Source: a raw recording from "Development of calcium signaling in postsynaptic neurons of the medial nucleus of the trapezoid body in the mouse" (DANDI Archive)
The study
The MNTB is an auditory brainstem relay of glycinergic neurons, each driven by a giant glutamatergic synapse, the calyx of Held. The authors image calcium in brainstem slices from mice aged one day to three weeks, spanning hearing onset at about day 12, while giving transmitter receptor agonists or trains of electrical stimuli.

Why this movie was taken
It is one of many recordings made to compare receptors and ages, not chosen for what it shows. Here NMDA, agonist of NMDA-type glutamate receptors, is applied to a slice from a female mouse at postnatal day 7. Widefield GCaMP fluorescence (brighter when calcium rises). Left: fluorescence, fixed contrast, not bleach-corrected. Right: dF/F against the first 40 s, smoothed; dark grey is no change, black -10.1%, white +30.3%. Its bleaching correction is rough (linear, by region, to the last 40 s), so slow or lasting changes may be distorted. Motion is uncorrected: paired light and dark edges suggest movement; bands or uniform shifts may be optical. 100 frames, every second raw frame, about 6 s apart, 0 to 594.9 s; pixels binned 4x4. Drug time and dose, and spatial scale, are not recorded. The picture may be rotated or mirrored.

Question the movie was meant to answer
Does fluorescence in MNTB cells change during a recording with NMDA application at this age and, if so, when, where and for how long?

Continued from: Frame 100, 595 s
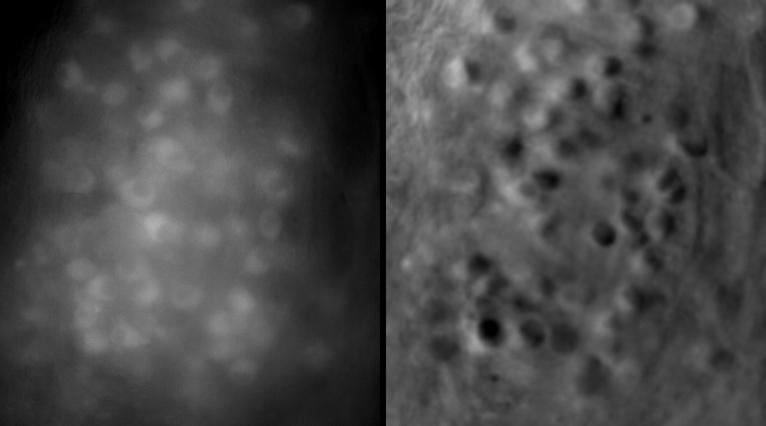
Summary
MNTB principal neurons normally receive glutamate from a calyx of Held. Applied NMDA bypasses it, opening receptors that admit calcium and depolarise the cell, and voltage-gated channels may add more. Pumps, exchangers and mitochondria then clear the load. Here the neurons stayed quiet, with slow fading and one-sided rims caused by slice drift, until about 150 s, when the tissue as a whole began to brighten. From 162 s the first soma filled, several others followed by 174-180 s, and scattered neurons joined through about 198 s. No wave crossed the group, which suits gradual drug arrival and cell-specific thresholds. Meanwhile somata and the tissue between them rose together by about 18%, fastest at 186-204 s, to a peak near 222 s. The lead of individual somata over their surroundings peaked at 198-216 s and was mostly gone by 300 s. The tissue-wide signal fell far more slowly: about 60% of its rise remained at 300 s, a little under half at 403 s and about a fifth at the end. No second response followed. Drift, focus change and bleaching left many somata dark in dF/F, which need not mean low calcium.

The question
Yes, fluorescence changes, though its link to NMDA is inferred. It rises across the whole cell group from about 150 s, peaks at about 222-234 s and decays over more than five minutes. On top of this, a subset of scattered somata responds individually from 162 s, for about one and a half to two and a half minutes in most. Whole-soma filling at 162-186 s, beside neighbours that lag behind the tissue, is the best evidence that cells respond; the shared rise is greatest over the cell group, which favours calcium in neuropil and out-of-focus neurons, but scattered light contributes and a change in illumination is not fully excluded. Band flickers affect mainly the upper and lower margins, so the middle of the field gives the reliable time course. Three other P7 recordings, with NMDA or AMPA and two of them from this mouse, also begin to rise at about 150-180 s and decline over minutes, which fits drug delivery at about that time. Drug time is unrecorded, and neither a blocker nor an agonist-free recording was available. True soma amplitudes and the fraction of responders remain uncertain because of haze and drift. The bleaching correction removed almost nothing here, as the tissue ended brighter than it began, so lasting calcium may be underestimated.

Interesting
1. Neighbouring neurons differ: the first responder fills while its adjacent partner does not, and an isolated round soma also lags behind the tissue. Receptor number, magnesium block or health could differ; in rat pups postsynaptic NMDA receptors are blocked at rest by magnesium (PMC5541344). The difference is fairly sure, its cause unknown. Test with motion-corrected confocal traces, repeat NMDA in low magnesium, and a final depolarisation with potassium.

2. Single somata lose their lead within about two minutes, while the shared signal takes several. Neuropil and deep cells may see the drug longer or clear calcium more slowly, or the somata may desensitise first; defocus could exaggerate the contrast. Order also varies between neighbours: in the upper pair one soma loads by 180 s and the other from 192 s. I am confident of the two time courses, less of the cause. Test with optical sectioning, brief local puffs of NMDA, and a dye in the bath.

3. The slice drifts roughly twice as fast at 144-192 s, as the response starts, and after the peak different parts of the tissue move by different amounts; later some somata sharpen into rings while others blur. A change in bath flow is likeliest for the early speeding, but NMDA-induced swelling would also move and deform tissue; confidence in swelling is low. Test with z-stacks, a calcium-insensitive marker, and recordings with vehicle or an NMDA receptor blocker.

